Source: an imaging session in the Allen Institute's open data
# Most inhibitory neurons in visual cortex grow more active while the picture stands still

A pattern that stays on a screen might be expected to drive the visual cortex less and less. In this mouse, most inhibitory neurons in the upper layers of primary visual cortex did the opposite. After a striped pattern appeared they settled to a low level for several seconds, then grew more active for as long as half a minute, above all while the mouse ran. A smaller group faded over the same time. The next change of pattern swung both groups back within about two seconds.

The climb looks like anticipation, since a change meant water. Yet it came earlier and grew larger late in the hour, when the mouse had stopped working for water. It more probably reflects slow adaptation that shifts activity from one set of inhibitory cells to another. It is visible here because this early stage of training leaves each picture on the screen for a long time.

## The cells and the task

Cortical inhibitory neurons, or interneurons, come in several families. Parvalbumin (PV) cells inhibit the bodies of excitatory neurons. Somatostatin (SST) cells inhibit their dendrites, and other interneurons too. Cells containing vasoactive intestinal peptide (VIP) mainly inhibit SST cells, and a further family is concentrated in layer 1. This mouse, a 16-week-old female, expressed the calcium indicator jGCaMP8s across inhibitory families. The recording shows them working together but cannot say which cell belongs to which, or what their net effect on excitatory neurons was.

Eight planes, nominally 28 to 308 µm deep, were imaged 9.5 times a second for an hour. The tissue drifted, so this account rests on 333 of the 621 detected objects: the cell bodies that stayed clear of the image border and reasonably steady in brightness. A handful may have been counted twice in neighbouring planes. Activity is given as ΔF/F, the fractional rise of fluorescence above baseline.

The mouse was head-fixed on a disc and ran 83% of the time. At this stage of training a stationary grating fills the screen and occasionally turns by 90°, with no blank between (Garrett et al., 2020, eLife). A lick within a second of the change earns water, and an early lick postpones the change. There were 275 changes, separated by a median of 9.6 s and at most 63 s. Sixteen came with free water.

For 25 minutes the mouse answered 79 of 81 test changes. It was also impulsive, cutting short 77% of trials with early licks. Then, having received about 0.8 ml of water, it gave up over some five minutes. In the last half hour it answered 9 of 153 changes, and ran faster than before. Most contacts with the spout then came at a sprint and may not have been licks, though they could still postpone a change.

## Two thirds of the cells climb and one sixth fade

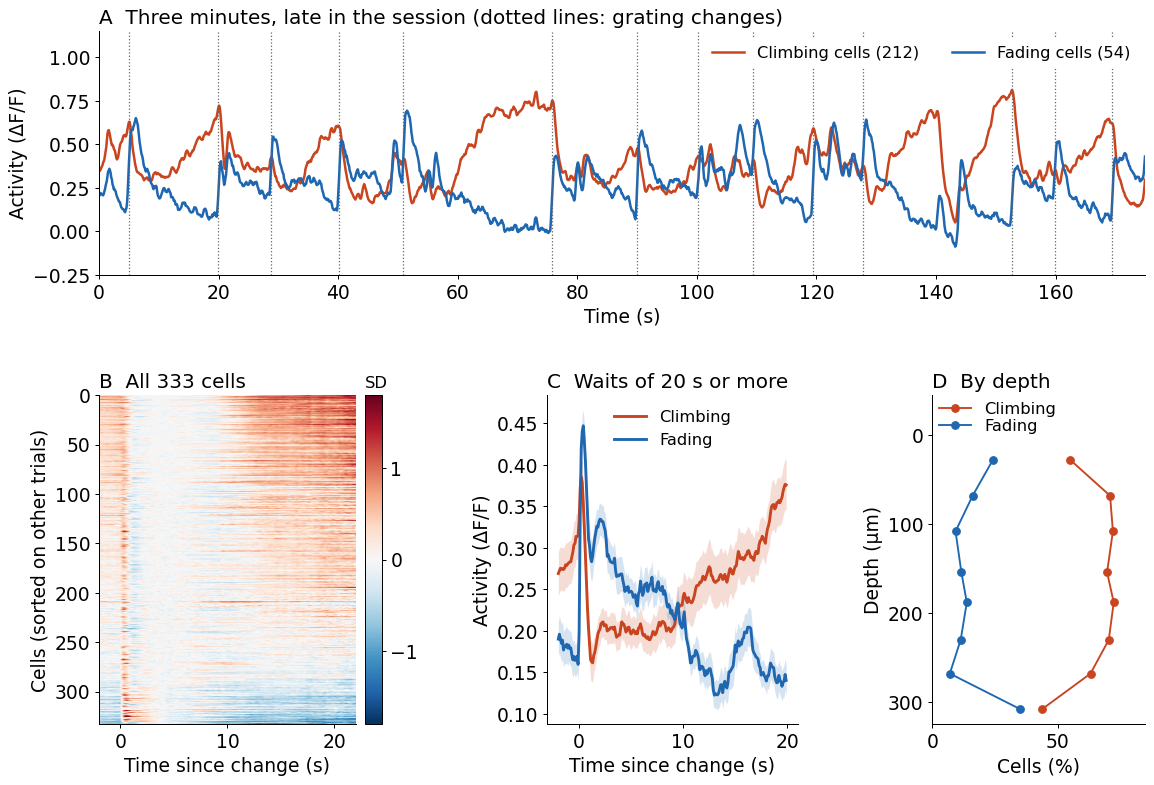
On 68 occasions a grating stayed for at least 15 s. Between the early part of these waits (2–6 s) and the late part (12–30 s), 212 cells, or 64%, became reliably more active. Their mean ΔF/F went from 0.19 to 0.37. Another 54 cells, or 16%, faded, from 0.28 to 0.13. With change times shifted at random, typically no cell did either. The climb was delayed: the median climbing cell was halfway up at 12.5 s, and most reached that point between 8 and 20 s. Both trends appeared with every grating. The climb averaged only 0.09 while the mouse was working, when it was reliable in a quarter of the cells, and 0.25 afterwards.

The groups were the two ends of a continuum, and differed in other ways. Every fading cell responded briskly to the change itself, with a median jump of 0.20, against 0.04 in climbing cells. Fading cells made up 35% of the deepest plane and 12% of the rest. Strong climbers, gaining more than 0.2, made up 26% of cells above 200 µm and 9% of those below.

Changes in movement did not create the trends. Running speed differed by about 1 cm/s between the early and late parts of a wait, and three quarters of each trend remained after allowing for running and licking. The climb occurred in all 13 waits of 13 s or more that contained neither a lick nor a reward. Running did, however, set its size. After the mouse gave up, climbing cells went from 0.21 with a young grating to 0.50 with an old one while it ran, but only from 0.08 to 0.17 in its brief spells of standing still. Fading cells were also much quieter at rest.

Climbing cells were just as common among all 621 objects, and among the steadiest cells. The surrounding mesh of labelled fibres also brightened, by about 4%, but 186 cells still climbed with that signal fully removed. The number of fading cells is less certain, ranging from 30 to 60 with the treatment of that background. The pupil was not available, so a slow change in arousal or in light entering the eye remains possible.

Other work suggests who these cells are. During 10 s of a drifting grating, SST cells mostly lose activity while VIP and PV cells gain it (Heintz et al., 2022, Nature Communications). SST and VIP cells inhibit each other, and VIP cells are suppressed by high contrast (Millman et al., 2020, eLife). A reasonable guess is that the fading cells are largely SST cells, and that their decline frees the others to respond to the drive that comes with running. In keeping with this, strong climbers and fading cells fluctuated in opposition even beyond the effects of elapsed time, grating and movement. The correlation was only −0.33, however, and opposite inputs from elsewhere could also produce it.

## A new picture resets the climb

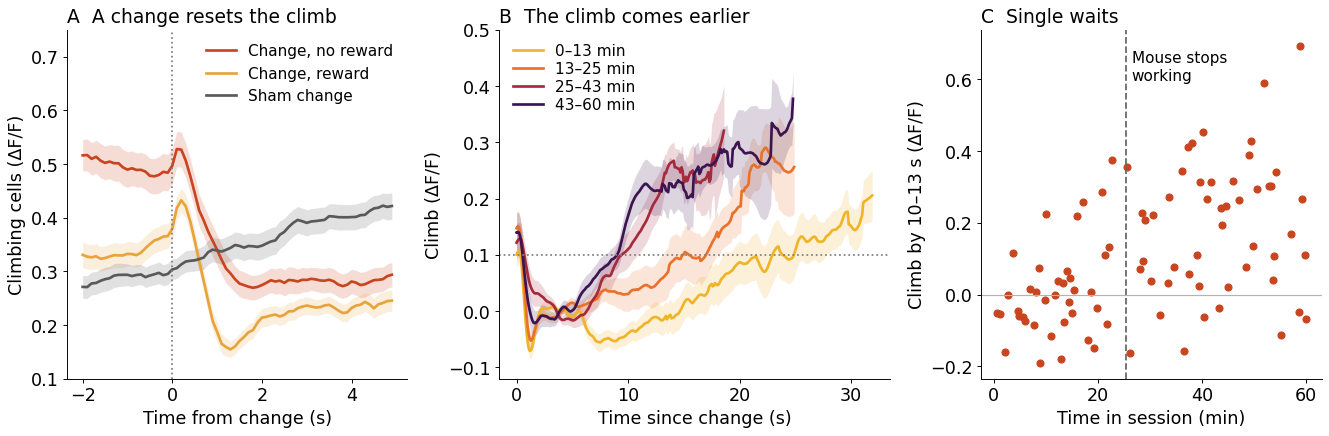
When a grating that had stood for at least 15 s was replaced, climbing cells gave a small twitch and then dropped. They were halfway down in 0.7 to 0.8 s, undoing in moments what had taken many seconds to build. The quick fall also shows that the climb is not simply a sluggish indicator accumulating signal.

Water was not needed. After 30 unrewarded changes the climbing cells fell from 0.48 to 0.28, and after 37 rewarded ones from 0.35 to 0.23. They also fell on the ten changes that the mouse ran through without stopping. Fading cells went the other way, from 0.10 or less to about 0.33 with or without water. At 44 sham changes, when the task's clock ran out but the picture stayed, the climb carried on, though most of these came earlier in a wait. The reset was incomplete, since longer waits left the climbing cells somewhat more active several seconds into the next grating.

A plausible guess is that a new orientation recruits excitatory neurons that have not yet adapted. These would drive the fading cells, which would suppress the climbers again. On this reading an old grating gradually comes to resemble an empty screen. The two 20 s periods before and after the task, when the screen was presumably blank, support that only in part. Fading cells were quiet in both. Climbing cells were very active in the last (0.71), but had already reached that level under the final grating and simply stayed there. In the first they were nearly silent (0.06), although the mouse was running. That one period hints that absence of a pattern is not enough to activate them.

## The climb speeds up as licking dies away

In the first 13 minutes, climbing cells needed about 23 s to gain 0.1 ΔF/F. In the next 12 minutes they needed 17 s, and in the two remaining stretches 9.5 and 9 s. The first figure is loosely determined (17–31 s), but its range does not overlap that of the last (7–10 s). Across 87 single waits, the gain reached by 10–13 s rose with time in the session, with a rank correlation of 0.51. Drifting focus is an unlikely cause, because the trend held in cells that brightened, cells that dimmed and cells that stayed steady.

Behaviour changed in step. Impulsive licking fell from about 19 bouts a minute in the first stretch to 8 in the second and about one thereafter, leaving aside contacts at a sprint. By 10–13 s, climbing cells had gained 0.01 in waits with such licks and 0.20 in waits without. Allowing for licking cut the correlation with time to 0.14, which was no longer reliable. Faster running also went with a larger climb, though it did not account for the trend.

Repeated braking and licking, or the engaged state behind them, may therefore hold the climb back. Another candidate is a slow shift in neuromodulation that makes these cells easier to release. A third is that the circuit adjusts to the pace of events, since with fewer early licks the mean wait shortened from 25 s in the first stretch to 11–13 s thereafter. VIP cells are known to ramp up between familiar flashed images, on a much shorter time scale (Garrett et al., 2020).

One session cannot separate these ideas, but it does argue against the climb being a readiness to lick. The level of the climbing cells just before a change did not predict reaction time (correlation −0.02). While the mouse worked, impulsive licking ran at a fairly even 0.17 to 0.25 bouts per second however old the grating was.

## Cells tell apart gratings of the same orientation

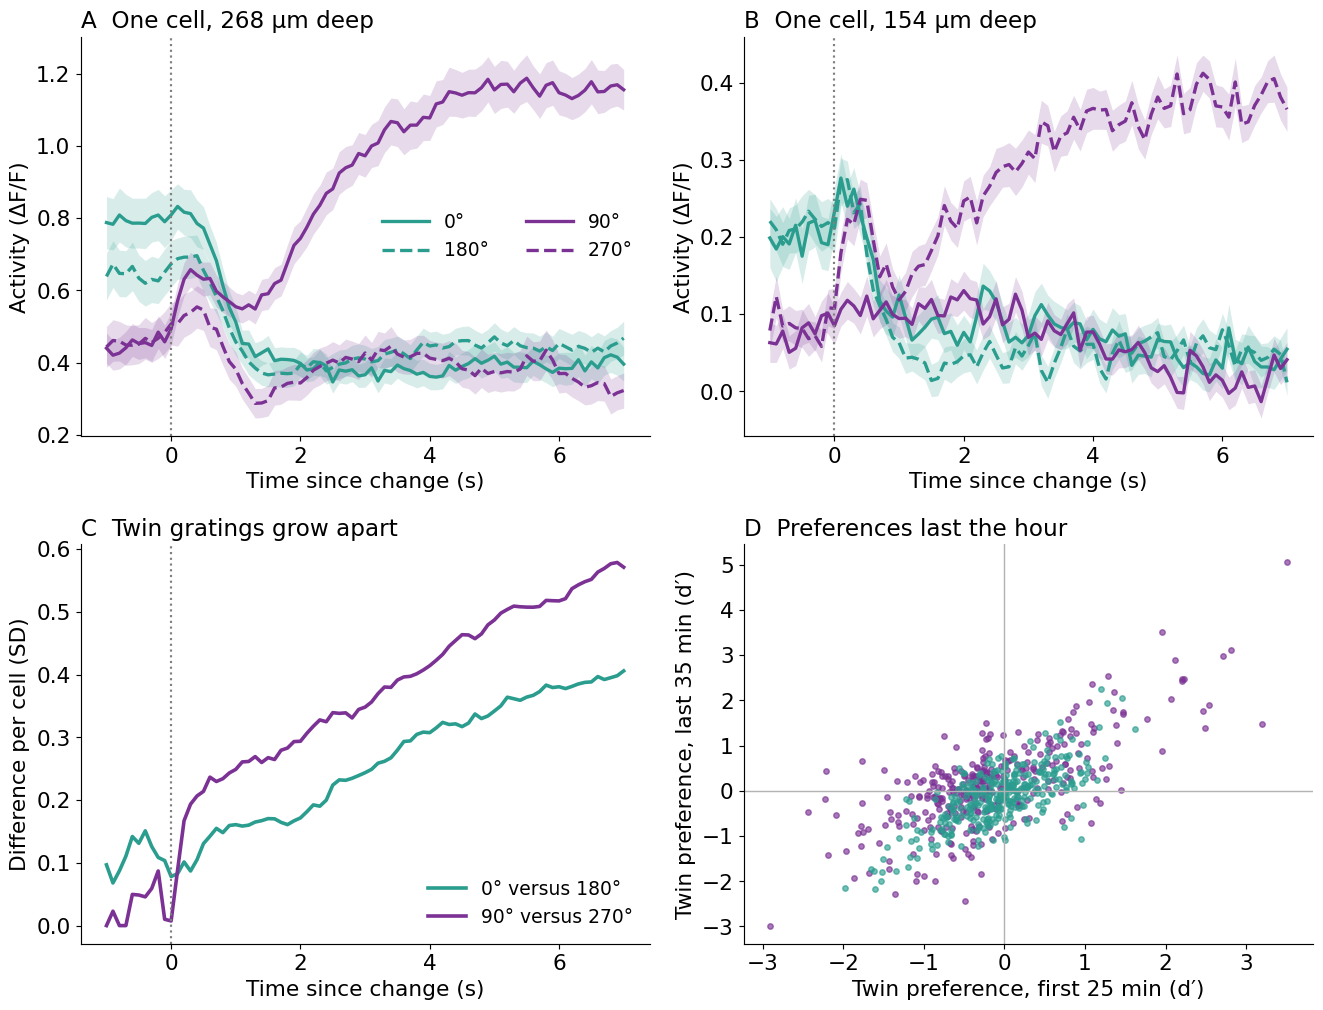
The gratings came at four angles: 0°, 90°, 180° and 270°. Stationary gratings 180° apart are twins. They share an orientation and should differ only in where the light and dark bars fall. Interneurons are often described as pooling their neighbours broadly, which ought to erase that difference.

Instead, 239 cells (72%) distinguished at least one pair of twins 3–7 s after the change, where scrambled labels gave at most four. The share was 84% below 200 µm and 61% above, and running did not explain it. Most differences were modest, but the most selective cells, like the two illustrated, gave a sustained response to one grating and treated its twin much like the perpendicular ones. Of the cells separating 90° from 270°, 91 preferred the first and 97 the second, so neither picture was simply stronger.

This selectivity started early and grew slowly. Only 54 cells distinguished twins in their initial response, although the population already told 90° from 270° on 98% of changes within 0.6 s. Between one and seven seconds after the change, the typical difference between twins more than doubled. Even gratings 16–20 s old could be identified from the population, in 32 of 34 cases. So the climb does not mean the cortex has lost the picture.

Preferences largely survived the mouse's loss of interest. Twin preferences in the first 25 minutes correlated at 0.72 with those in the remainder. Of 240 cells selective early on, 62% kept the same favourite among the four gratings, against 30% by chance. The population was steadier than its members: a readout built on the first 25 minutes named the grating correctly on 95% of later presentations.

The likely source is sustained input signalling whether a light or a dark bar covers each cell's patch of visual space. Mouse visual cortex contains domains dominated by responses to light or to dark (Tring et al., 2022, Nature Communications), so local pooling need not cancel the difference. Against a simple map, cells within 50 µm of each other shared a twin preference only 50–53% of the time, although deeper cells showed a gradient across the field for one pair. A guess is that each cell draws on a selective set of inputs, whose differences stand out more as the shared response to the change dies away.

## The cortex and the legs still register changes that the mouse ignores

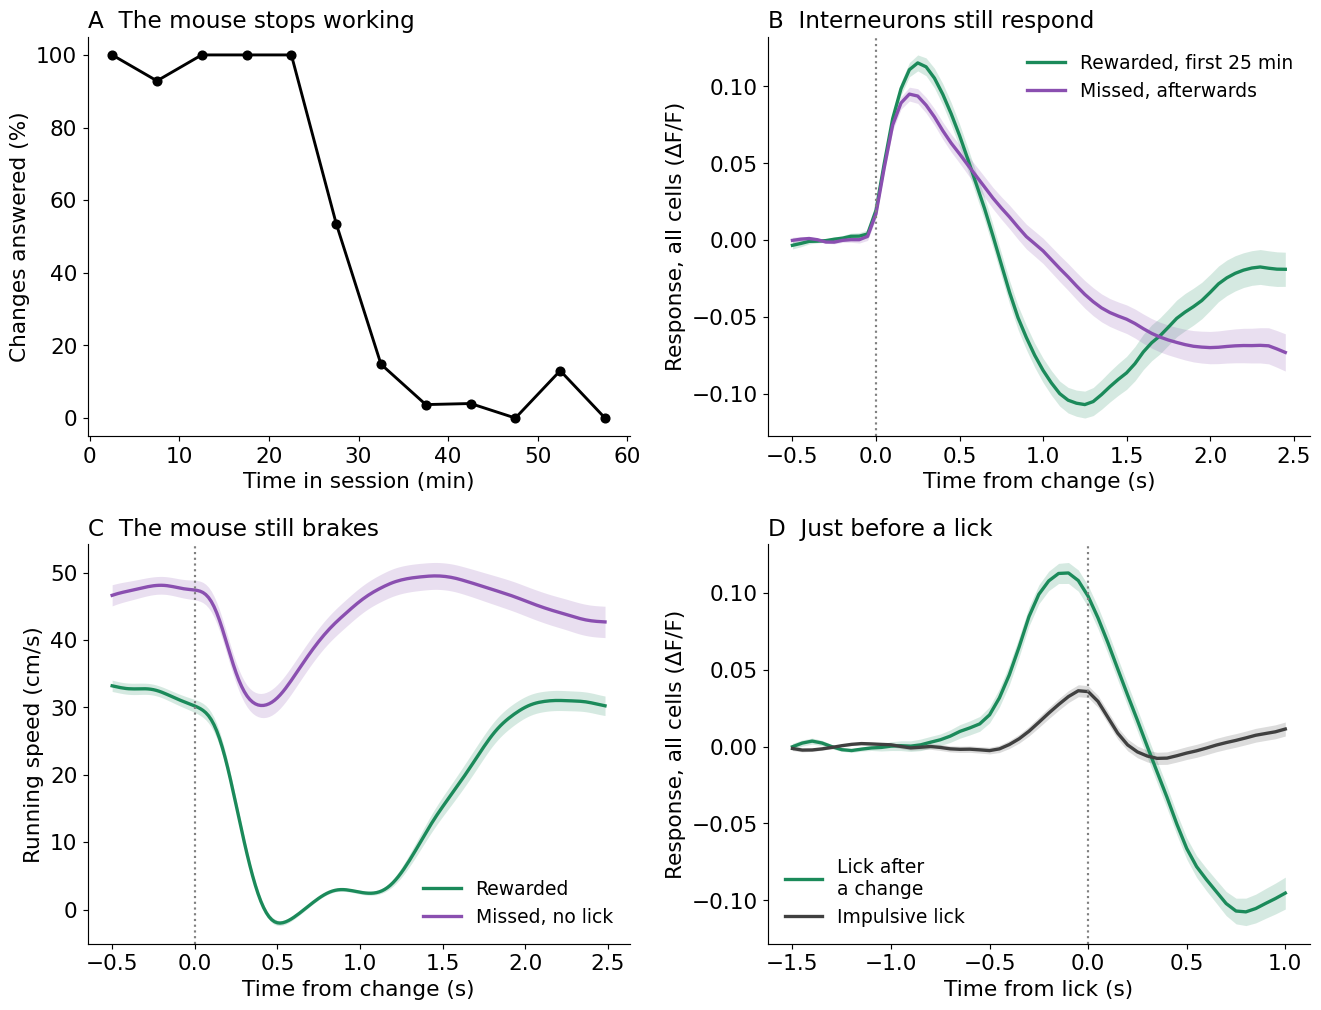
The change itself excited 80% of the cells and suppressed 7%. This volley began within one imaging frame, about 0.1 s, and peaked near 0.2 s, ahead of the median lick at 0.41 s. It averaged 0.103 ΔF/F on rewarded changes in the working period and 0.088 on later misses. Much the same cells carried it, with a correlation of 0.87 across cells. The 15% difference was no longer reliable once running, prior activity and length of wait were allowed for. Rewarded changes were followed by a deeper dip at about one second, when the mouse stood still to drink.

The mouse also went on reacting. On 105 late changes that it met at a run and did not lick for, it slowed from 48 to 31 cm/s, beginning within about 0.15 s, and then sped up again. It lost more than 5 cm/s on 77% of these changes, compared with 37% of random moments. The volley was equally large on the few changes without braking, so it is not a by-product of slowing.

Most misses were therefore not failures to see. The signal reached both cortex and limbs, and what had gone was probably the wish for water. The braking could be a remnant of the learned stop-and-lick response. It could also be the innate arrest that sudden light evokes through visual cortex and the superior colliculus (Liang et al., 2015, Neuron).

## A different, smaller signal precedes impulsive licks

While working, the mouse ran in surges, slowing about every 2.5 s, and licked at three quarters of these slowdowns. Before 235 lick bouts made with no change on the screen, the interneurons began to rise about 0.3 s ahead of tongue contact. The rise averaged 0.025 ΔF/F, a quarter of that before a correct lick, and was reliable in 171 cells.

It was not a faint copy of the visual response. Its pattern across cells barely resembled the response to a change (correlation 0.12). The fading cells, which respond five times as strongly to a change as the climbing cells do, rose no more than those cells before a lick. Milder slowdowns without a lick brought no rise, but running speed could account for about half of it. The signal probably reports the coming movement, or the arousal that goes with it. It gives little support to the idea that the mouse usually licked because its visual cortex had signalled a false change.

## Activity is dense, with rare shared volleys

These cells mostly varied around a continuous level of activity. For the median cell, the busiest tenth of all seconds held 45% of its inferred calcium events. Cells tended to move together, with 82% of pairs positively correlated and a median correlation of 0.18, or 0.10 with the background fully removed. A single change lifted a median of 21% of cells clearly above their noise, against 5% at sham changes.

On 93 occasions, once or twice a minute, the cells that respond to changes rose together as sharply as for a typical real change, although the picture had not moved. During the working period, 21 of 32 such volleys were followed by a lick within a second. Moments matched for running and recent licking gave 31%. These volleys could be false perceptions, or could simply accompany the braking that leads to a lick, and they preceded only 9 of the 235 impulsive bouts above. Later in the session most volleys, 44 of 61, came as the mouse set off from a standstill.

Eye movements are a plausible cause. They shift the stripes on the retina and also send a non-visual signal to this cortex through the thalamus (Miura and Scanziani, 2022, Nature). A jolt of arousal or of the tissue itself cannot be excluded. Whatever their origin, the volleys did not on average reset the climbing cells. After 13 volleys that came while the mouse ran and those cells were already active, they stayed at 0.37, whereas real changes took them from the same level to 0.23. A brief surge of interneuron activity was not enough to turn the circuit back, whereas a new picture was.

